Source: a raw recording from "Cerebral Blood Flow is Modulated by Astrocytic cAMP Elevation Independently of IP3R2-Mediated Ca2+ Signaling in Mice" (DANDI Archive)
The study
The authors ask whether a rise in cAMP in mouse cortical astrocytes changes blood vessel diameter, and whether that needs calcium release through the IP3 receptor type 2. bPAC, a bacterial enzyme that makes cAMP under blue light, is expressed in astrocytes by AAV.

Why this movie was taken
It is one of many recordings in the collection, which also includes control mice, IP3R2 knockouts, startle and whisker stimulation; it was not chosen for what it shows. A 10-week-old male bPAC mouse under ketamine-xylazine is imaged from above over somatosensory cortex with a one-photon macroscope. Left: fluorescence of a red astrocytic calcium indicator, brighter when calcium rises; vessels are dark and single cells are not resolved. Right: smoothed brightness change from the first 14 s (mid-grey none, white brighter, black dimmer; range ±41.3%). Blood volume, movement and bleaching also alter brightness; neither motion nor bleaching was corrected. The clip is an excerpt covering 0 to 89.4 s, 150 frames about 0.6 s apart, each averaging 3 raw frames. A 25 ms blue-light pulse is expected at about 14 s, a time taken from the study's other recordings, not stored in this file. Spatial scale is not recorded.

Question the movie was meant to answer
Does the astrocytic calcium indicator signal, or the appearance of the vessels, change after the blue-light pulse, and if so when, where and in which direction?

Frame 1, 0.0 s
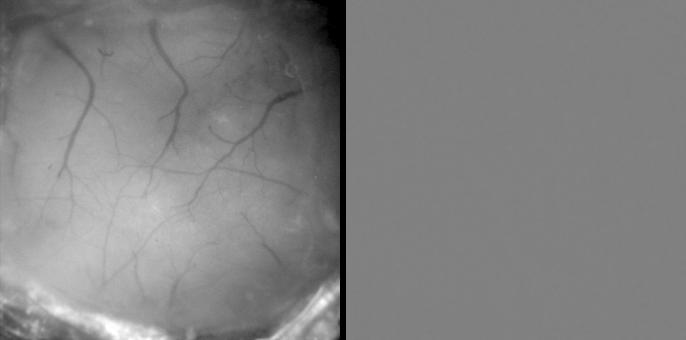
Astrocytes tile this somatosensory cortex, reaching synapses with fine processes and wrapping penetrating arterioles and capillaries with endfeet, so they can sense neuronal and neuromodulatory activity and may adjust vascular tone. Here the indicator reports their pooled calcium as a diffuse glow from the tissue, while the branching surface vessels stand out dark, mainly because haemoglobin absorbs light and the blood carries no indicator. Trunks taper into finer branches across the window, but shape alone does not securely separate arteries from veins.

In astrocytes, calcium released from the endoplasmic reticulum comes largely through IP3R2, usually downstream of Gq-coupled receptors. The experiment enters by another route: blue light will make bPAC convert ATP to cAMP inside the astrocytes, testing whether cAMP alone changes vessel diameter and whether that needs IP3R2 calcium release.

For now the astrocytes are at rest, before the expected pulse. The change map is almost uniformly neutral, with no local calcium event and no vessel pattern, so calcium signal and blood volume lie close to their early average. Ketamine-xylazine probably contributes, since anaesthesia suppresses astrocyte calcium signalling in other studies. Uneven resting glow probably reflects expression, illumination and tissue depth as much as calcium.

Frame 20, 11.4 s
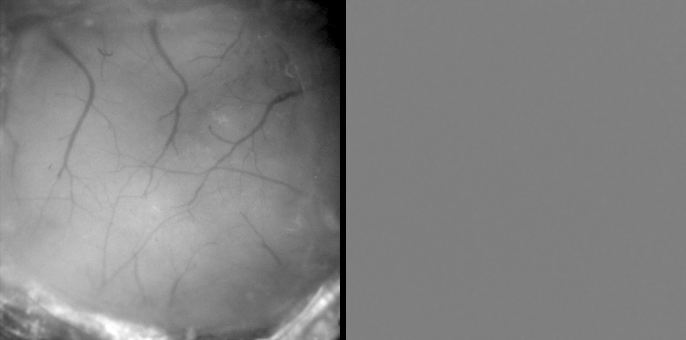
The astrocytes stay at rest through the last seconds before the expected pulse. The change map remains evenly neutral over both tissue and vessels, so no calcium wave or synchronous surge crossed the cortex, and the surface vessels keep their course and apparent calibre. The tissue signal slips by only about half a percent over these seconds, less at the window margin, which fits slight bleaching or a slow physiological drift; it is small, but it means the baseline is not perfectly flat. The map's wide range could also conceal slow vasomotion of a few percent, and calcium microdomains in single astrocyte processes would be lost in the pooled glow.

This gives a nearly steady baseline with no measurable movement, against which a later change can be judged. It does not report cAMP itself: bPAC has low but measurable dark activity in other work (PMC8522238), so resting cAMP could be slightly raised without the calcium indicator showing it.

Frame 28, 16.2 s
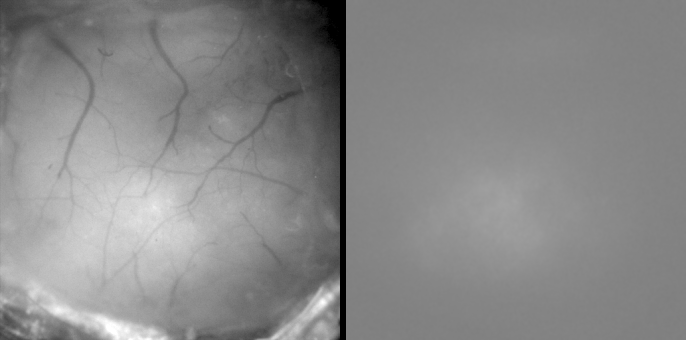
The astrocytes in one broad patch of cortex, around the finer vessel branches, now begin to raise their calcium together. They are still at baseline at 14.4 s; a faint rise of nearly 3% is clear by 15.6 s and reaches about 10% at the patch's centre by 16.2 s, with a weaker rise extending outward.

The onset follows the expected pulse by about 1 to 2 s. A direct effect of the flash on the indicator would be immediate, so this lag fits a biochemical chain better: bPAC makes cAMP, which probably promotes calcium release from the endoplasmic reticulum. In other cells PKA phosphorylates IP3R2 and strengthens IP3-evoked release (PMC5471599), but the movie does not show those steps. A spontaneous surge is unlikely: a second recording of this mouse rises at the same moment in the same patch, other bPAC recordings follow within a few seconds, and a control mouse given the pulse shows no rise. The patch may mark where light or bPAC expression is strongest.

Less blood could also unmask fluorescence, but the brightening is diffuse rather than vessel-shaped, and the surface vessels show no calibre change yet.

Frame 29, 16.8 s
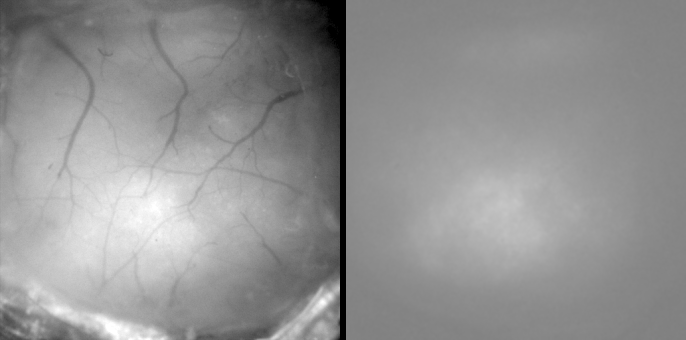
The astrocytes' calcium rise is now accelerating: at the patch's centre the indicator's increase roughly doubles in 0.6 s, from about 10% to just over 20%, and weaker rises reach much of the surrounding cortex. Such steepening is what regenerative release would give, since calcium itself sensitises IP3 receptors to open further, though this movie cannot identify the receptor.

The patch brightens nearly in place, and a separate faint band also strengthens near the far edge of the window, beyond less responsive tissue around the large vessel trunks. That argues against one wave passing from cell to cell; astrocyte waves elsewhere usually travel only tens of micrometres per second. A shared trigger, such as light-driven cAMP or a neuromodulator surge, probably recruits many astrocytes in parallel, with local differences in strength or delay.

The surface vessels keep their apparent calibre, so a visible calcium rise precedes any detectable diameter change.

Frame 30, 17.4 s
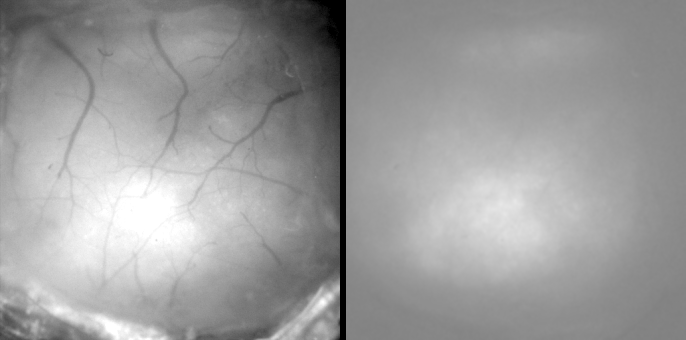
The astrocytes keep raising their calcium at a fast but no longer steepening rate: the indicator's increase at the patch's centre goes from just over 20% to roughly 32%, a step about as large as the one before. The near-constant rate suggests that release from the stores still outpaces the pumps returning calcium to the endoplasmic reticulum. It weakens the earlier hint of regenerative acceleration, although the indicator's binding speed and averaging over many slightly staggered cells could also straighten the curve.

Astrocytes in the surrounding cortex climb too, while the same mottled spots persist within the patch. The response is therefore mostly strengthening in place, with no sharp front, which still favours a shared trigger over cell-to-cell spread. The far band rises only modestly.

The surface trunks show no visible calibre change. At the brightest spot the glow is nearly clipped in the raw view, so small changes in the finest vessels there could be missed.

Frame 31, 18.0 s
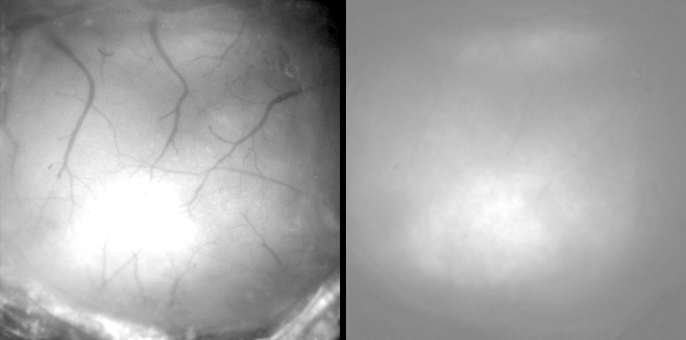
The astrocytes' calcium is still climbing, though perhaps more slowly at the patch's centre: the indicator's increase there goes from about 32% to nearly 40%, a slightly smaller step than before. Pumps returning calcium to the endoplasmic reticulum may be starting to catch up with release, or the indicator may be nearing saturation. The map is also close to its upper limit, so the slowing is tentative.

Astrocytes in the rest of the patch and the surrounding cortex keep rising, and the far band strengthens too, so weaker or later-responding regions are still being recruited.

Faint dark lines now follow several surface vessels in the change map, showing that these strips brighten less than the tissue beside them. Vessels carry no indicator, so this contrast is expected as astrocytes brighten; slight dilation, added blood or a small shift could contribute. The large trunks show no clear calibre change, and the finest vessels at the patch's core are now lost in display clipping, so their calibre cannot be judged.

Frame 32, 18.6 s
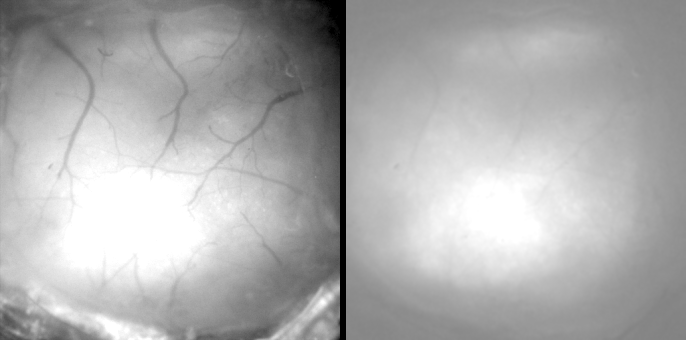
The astrocytes' calcium rise is still building about 4 to 5 s after the expected pulse. At the patch's centre the indicator's increase now exceeds the map's 41% ceiling, so any peak there can no longer be read. The cells flanking that core remain readable and brighten further, but by smaller steps than before, roughly 6% in 0.6 s after about 7%. That supports the slowing suggested earlier and shows it is not merely a display limit, although release or influx still outpaces clearance across much of the cortex. The patch keeps its outline and the far band also strengthens, with its own slowing beginning slightly later, again fitting many astrocytes driven in parallel better than a travelling wave.

The dark lines along the large trunks are sharper in the change map, and a finer vessel now shows across the far band. They deepen in proportion to the brightening of the astrocytes beside them, as expected for unlabelled vessels. The trunks neither shift nor change width by more than about 2%, so neither movement nor dilation is needed to explain them.

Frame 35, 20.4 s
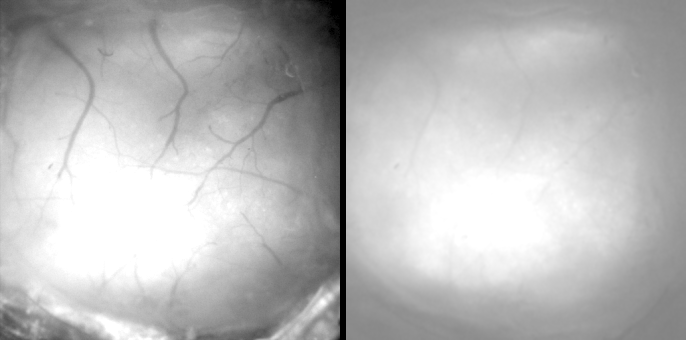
The astrocytes' calcium rise is slowing about 5 to 6 s after the expected pulse. The area above the map's 41% ceiling widens clearly until 19.8 s, then its edge barely moves by 20.4 s. That growth is flanking cells crossing the display limit as they brighten, not a wave front. The simplest reading is that pumps and store depletion now nearly balance release at this margin, though indicator saturation could look the same; the core itself cannot be read. Surrounding cortex and the far band still gain slightly, so the weaker regions probably lag.

A 25 ms pulse could sustain this because bPAC stays active for many seconds after light in other work, so cAMP may still be elevated; cAMP is not measured here.

The trunks keep their apparent calibre. Their dark lines strengthen only modestly, and finer vessels now show at the patch's lower margin, as brighter surrounding astrocytes alone would produce. Small dilation remains possible but is not demonstrated.

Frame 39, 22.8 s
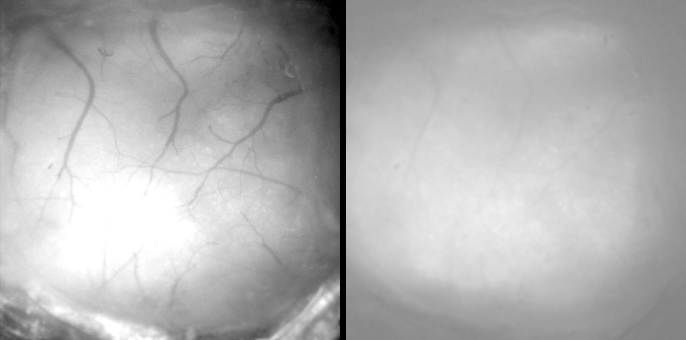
The astrocytes' calcium has passed its peak, about 6 s after the expected pulse, and clearance now outpaces release. At the patch's centre the above-ceiling area is already shrinking at 21.0 s and gone by 22.2 s; by 22.8 s the increase there is down to roughly a third above baseline. SERCA pumps refilling the endoplasmic reticulum, extrusion across the plasma membrane, store depletion and calcium-dependent closing of IP3 receptors could all contribute. Falling calcium need not mean cAMP has fallen.

The surrounding astrocytes and far band dim over the same seconds, so no wave is retreating, and the far band's supposed lag must be small. The core loses most, leaving it barely brighter than its flanks, where mottled spots persist.

Added blood could absorb some fluorescence, but the fall is diffuse. Fine vessels reappear around the core because clipping shrinks, not because they demonstrably dilate; the trunks show no clear calibre change.

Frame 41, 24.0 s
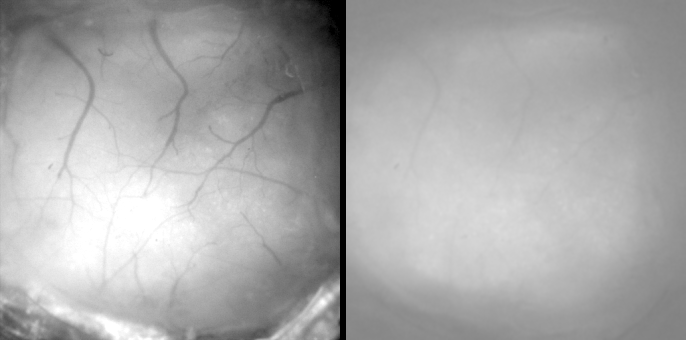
The astrocytes keep clearing calcium across the whole responding cortex. The indicator's increase at the patch's centre falls from roughly a third above baseline to a little over a quarter in 1.2 s, clearly slower than the steepest part of the rise. That asymmetry is expected when fast channel release is followed by pumping and extrusion, although slow unbinding from the indicator and any remaining cAMP-driven release could also stretch the decay.

The mottled spots fade in proportion to the overall signal while the flanks and far band dim, so the response is declining in place, with the strongest responders losing most.

Dark lines along the trunks and several finer branches persist in the change map, little weaker than 1.2 s earlier although the tissue around them has dimmed. Astrocyte brightening alone should leave them fainter, so the trunks absorb perhaps 0.1 to 0.2% more light than expected. A second recording of this mouse shows the same small excess, so slight extra blood is plausible, but the trunks do not measurably widen and the effect is close to the noise. The core's fine vessels are visible again mainly because display clipping has receded.

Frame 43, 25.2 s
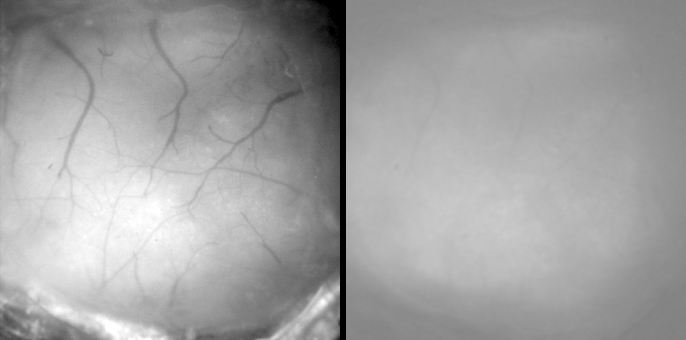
The astrocytes are still returning toward rest about 11 s after the expected pulse. The indicator's increase at the patch's centre falls steadily from a little over a quarter above baseline to just under a quarter in 1.2 s, and the flanks and far band dim with it. Calcium clearance therefore continues across the whole responding cortex, although the cells remain well above their starting level. The mottled spots fade in step with the patch, so spots and surroundings share much the same fractional decay; differences in expression or slow drift could set some of the remaining glow.

The dark lines along the trunks now fade as the surrounding astrocytes dim. Contrast between indicator-filled tissue and unlabelled vessels therefore explains most of them, and any slight extra absorption by the trunks is already shrinking. The trunks show no change of width beyond about 2%, so any vascular response so far is too small to detect here, or delayed.

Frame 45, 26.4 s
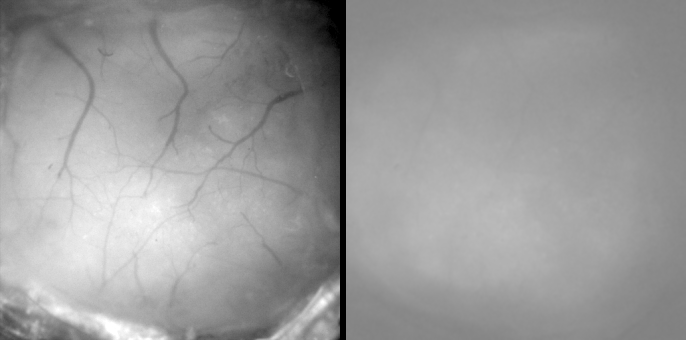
The astrocytes keep lowering their calcium about 12 s after the expected pulse, but slightly more gently. The indicator's increase at the patch's centre slips from just under a quarter above baseline to a little under a fifth in 1.2 s, a slightly smaller step than the one before. A rate that shrinks with the remaining excess is what pumps and extrusion working on falling calcium would give, though slow indicator unbinding or lingering cAMP-driven release could produce the same tail. The far band and the cortex around the trunks dim too, to about a tenth above baseline, so the elevation is shallower but still graded, with the patch about twice as high as the far band.

The dark lines along the trunks have faded further in the change map, leaving only faint traces. They fade with the astrocytic signal, which further supports indicator contrast over dilation as their main cause. The trunks keep their width to within about 2%, although smaller changes would be missed here.

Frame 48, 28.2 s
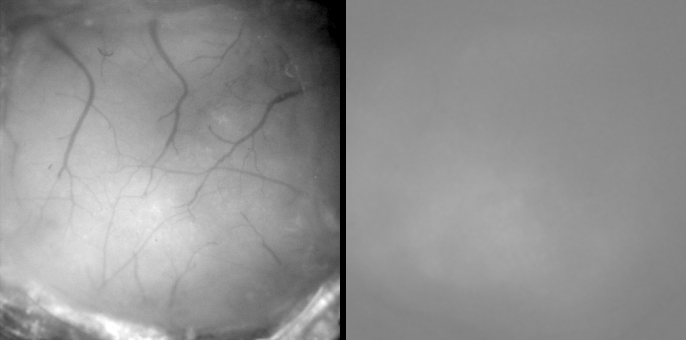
The astrocytes around the original patch are now nearing rest, about 14 s after the expected pulse, while those in the patch keep some excess calcium. The indicator's increase at the patch's centre slips from a little under a fifth to roughly an eighth above baseline over 1.8 s, slower again than before. Meanwhile much of the cortex around the trunks drops to only about 5 to 6% above baseline and the far band has almost merged with its surroundings. The patch therefore stands out more clearly against what remains.

Weaker responders had less calcium to clear, so they would reach rest first. Lingering cAMP-driven release in the patch could add to its tail, but so could slow indicator unbinding. Diffuse blood-volume gain might also dim the surround.

The trunks' dark lines have essentially vanished from the change map and their width is unchanged to within about 2%, so sustained dilation large enough to see here is not supported.

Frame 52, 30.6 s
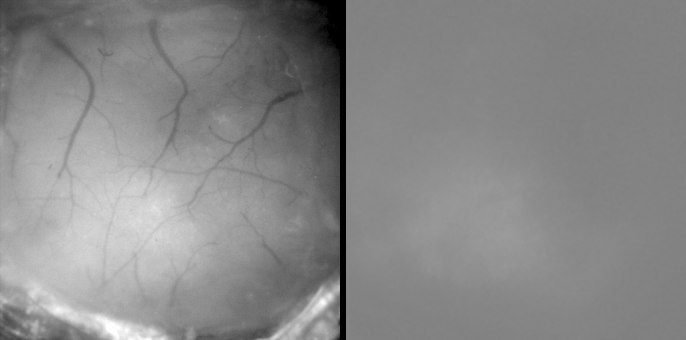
The astrocytes around the patch have essentially returned to their starting calcium about 16 to 17 s after the expected pulse, and those in the patch are finishing more slowly. The patch's increase eases from about an eighth to roughly 7 to 8% above baseline over 2.4 s, in small steps, while cortex around the trunks settles within a percent or two of neutral and the far band disappears. Pumps and extrusion have thus removed most of the excess, as expected for a transient whose rate of fall shrinks with what remains.

The return shows that the astrocytes can re-establish resting calcium, not that cAMP has fallen: calcium release may have desensitised while cAMP persists.

The surround does not fall clearly below its early average, so large bleaching or added blood is unlikely, although small losses could be hidden under residual calcium. The trunks leave no lines in the change map and keep their apparent calibre.

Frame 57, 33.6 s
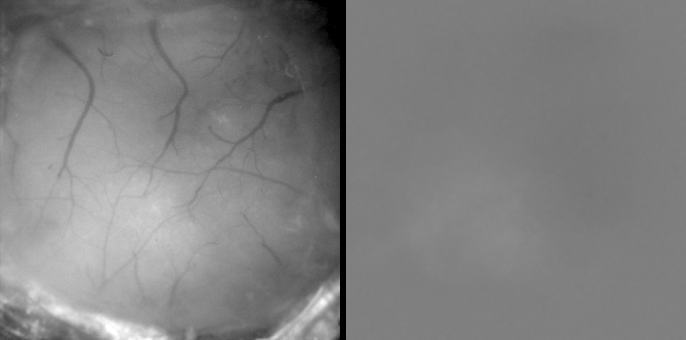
The astrocytes in the patch have now cleared most of their remaining calcium, about 19 to 20 s after the expected pulse. The indicator's increase there eases gradually from roughly 7 to 8% to about 2% above baseline over 3 s, with no second surge. Whatever cAMP remains is therefore not driving a visible calcium plateau, either because it has fallen or because release no longer responds to it.

The surrounding cortex keeps drifting down too: the far band and the tissue beside the patch pass through their early average at about 31 s and now lie roughly 2% below it. Slow bleaching, a small diffuse gain in blood volume, or calcium dipping below rest while stores refill could each contribute. A control mouse given the same pulse has dimmed by well under 1% at this point, so bleaching alone would have to be faster here.

The dimming does not follow the vessels, and the trunks keep their width, so it gives no direct evidence of dilation.

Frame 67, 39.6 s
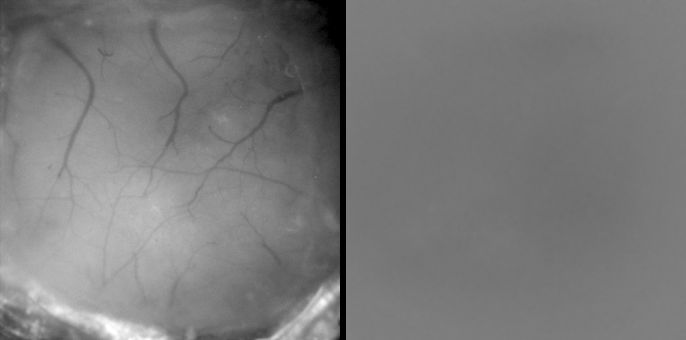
The astrocytes in the patch have lost the last of their visible excess calcium about 25 s after the expected pulse. Their signal passes through its early average at roughly 35 s and by 39.6 s sits about 4% below it, leaving the patch barely distinguishable from its surroundings.

The surrounding cortex falls in parallel, to about 5% below baseline in the tissue beside the patch, so the faint undershoot seen at 33.6 s is now a sustained trend. Because weak and strong responders sink together, something common is probably added to calcium clearance. Diffuse blood-volume gain from small vessels too fine to follow here would absorb more light, and would be a plausible delayed effect of astrocytic cAMP. Calcium below rest while stores refill could look similar. Bleaching probably adds only part: a control mouse given the same pulse dims by about 1% over this time, and here responding tissue dims more than the window margin.

The trunks keep their width and only just dim less than the tissue beside them, as unlabelled vessels would, so dilation is still not demonstrated.

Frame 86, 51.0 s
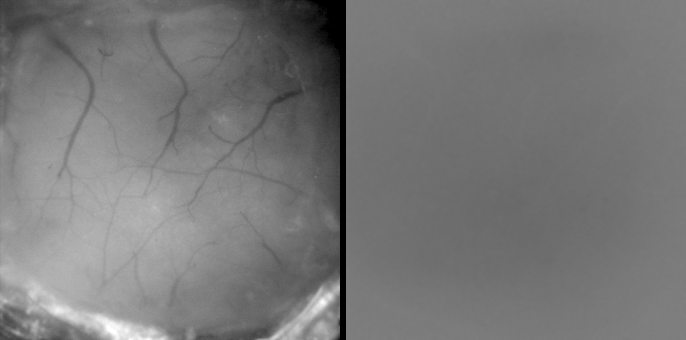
The astrocytes of the original patch have moved from just below rest into a deeper undershoot. Their signal slips from about 4% below its early average to roughly 7%, mostly by about 47 s, then levels off. Tissue beside the patch, already dim, changes little, so the strongest responders now lie in the dimmest area: over this longer interval the patch falls further than its surroundings, and the map of dimming closely mirrors the map of the earlier calcium rise.

That match favours an aftereffect of the response over uniform bleaching. Calcium may sit below its early level while stores refill or extrusion outlasts release, or small vessels in the activated tissue may hold more absorbing blood. Bleaching is probably a minor part, since a control mouse dims by only about 1% by this time, but the patch is also among the brighter tissue at rest, so locally stronger illumination could still make bleaching look patchy.

No second calcium surge appears. The surface trunks keep their width to within about 2% and dim slightly less than the tissue beside them, as vessels without indicator should, so a delayed dilation remains unproven.

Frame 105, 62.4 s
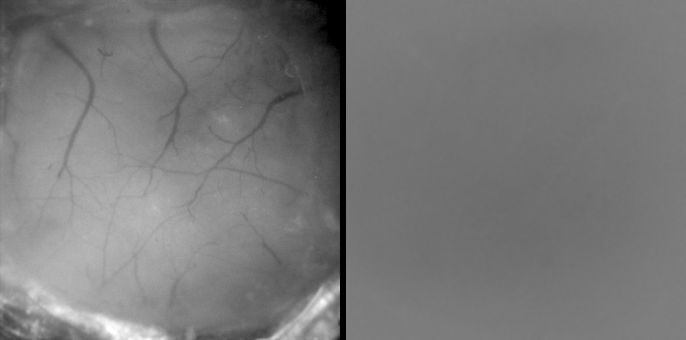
The astrocytes' slow undershoot has stopped deepening, about 37 to 48 s after the expected pulse. Signal over the original patch holds near 7% below its early average until about 56 s, then lifts slightly to about 6% by 62.4 s. The tissue beside the patch and the far band lift by about half a percent too, so the change is small but shared, and the broad dim area keeps its place.

The halt weakens uniform bleaching as the main cause, since steady illumination would be expected to keep dimming the indicator; a control mouse is still losing signal slowly over the same seconds. A lasting aftereffect fits better: calcium held slightly low while stores and pumps rebalance, or a sustained small gain of absorbing blood in fine vessels. The movie cannot separate these.

No second calcium surge appears, so any remaining cAMP is not visibly driving release. The surface trunks still dim a little less than the tissue beside them and do not widen, leaving delayed dilation undemonstrated.

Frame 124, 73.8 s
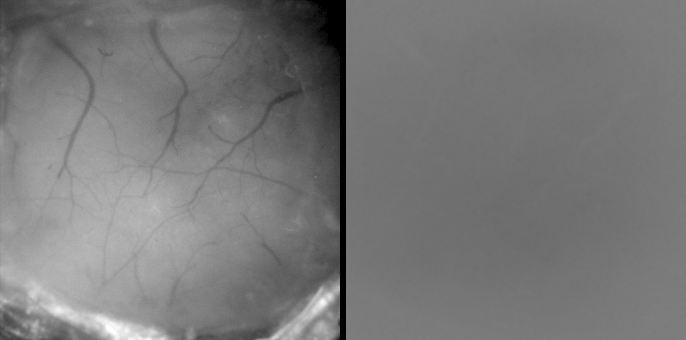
The astrocytes stay in their slow undershoot with no new calcium surge about 60 s after the expected pulse. The dim area over the original patch holds near 6% below its early average, so the slight lift seen at 62.4 s does not continue as a recovery.

Faint pale lines can be traced along parts of the large trunks in the change map. These strips have lost about 0.4 to 0.6% less brightness than the tissue beside them. The contrast is not a new event: it built up with the undershoot from about 36 s and has grown only slightly since. Vessels without indicator should dim less when the indicator around them falls, so most of it mirrors the dark lines seen during the calcium rise. A small part exceeds that expectation and could reflect slightly less blood in the trunks. The tissue has not shifted, and the trunks' width is unchanged except for one that may be about 2% narrower, near the limit of measurement. Dilation of these vessels would predict the opposite; fine vessels could behave differently.

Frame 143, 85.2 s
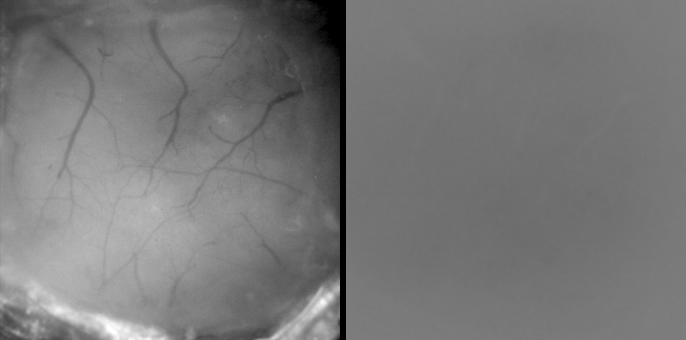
The astrocytes remain in their shallow undershoot about 71 s after the expected pulse, with no second calcium surge. Signal over the original patch stays near 6% below its early average and the broad dim area keeps its place, so whatever sets this lower level, whether slightly reduced calcium, extra absorbing blood in fine vessels, or some bleaching, is now close to steady. Any cAMP still present is not visibly driving release.

The pale lines along the large trunks persist at about the same strength, 0.3 to 0.6% against the tissue beside them, so the trunks hold a steady relation to the dimmed astrocytes rather than responding anew. The trunk on the window's outer side may be narrowing very slowly, by 2 to 3% in all, but a control vessel drifts by about as much, so this cannot be credited to cAMP. The clear response in this recording therefore remains the early calcium transient, with vascular change undemonstrated at this resolution.

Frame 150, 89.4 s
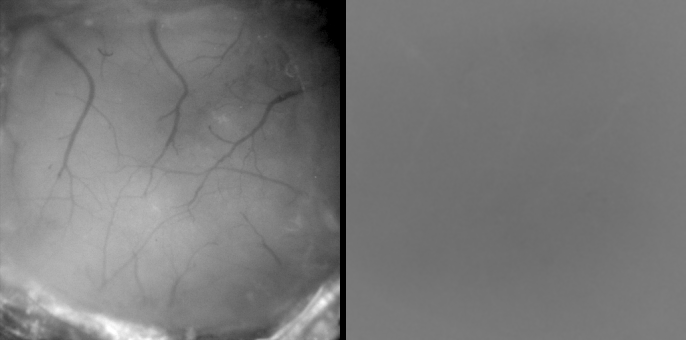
The astrocytes end the recording, about 75 s after the expected pulse, still in their shallow undershoot. Signal over the original patch holds near 6% below its early average with no second calcium surge, so whatever sets this level has neither recovered nor deepened visibly for the last half minute.

Faint pale lines remain along parts of all three large trunks, with the same small contrast as a few seconds earlier. That steadiness fits vessels without indicator lying in dimmed tissue, and shows no rhythmic vasomotion. No trunk widens; the one that seems 2 to 3% narrower changes no more than a control vessel does.

The recording therefore shows one broad, transient calcium rise soon after the expected pulse, cleared within about 21 s. A control mouse given the pulse shows no such rise, so it probably depends on bPAC, consistent with cAMP recruiting store release. Without an IP3R2 knockout here it cannot establish the route. It also leaves open diameter changes below about 2% in the trunks, and larger ones in fine vessels.

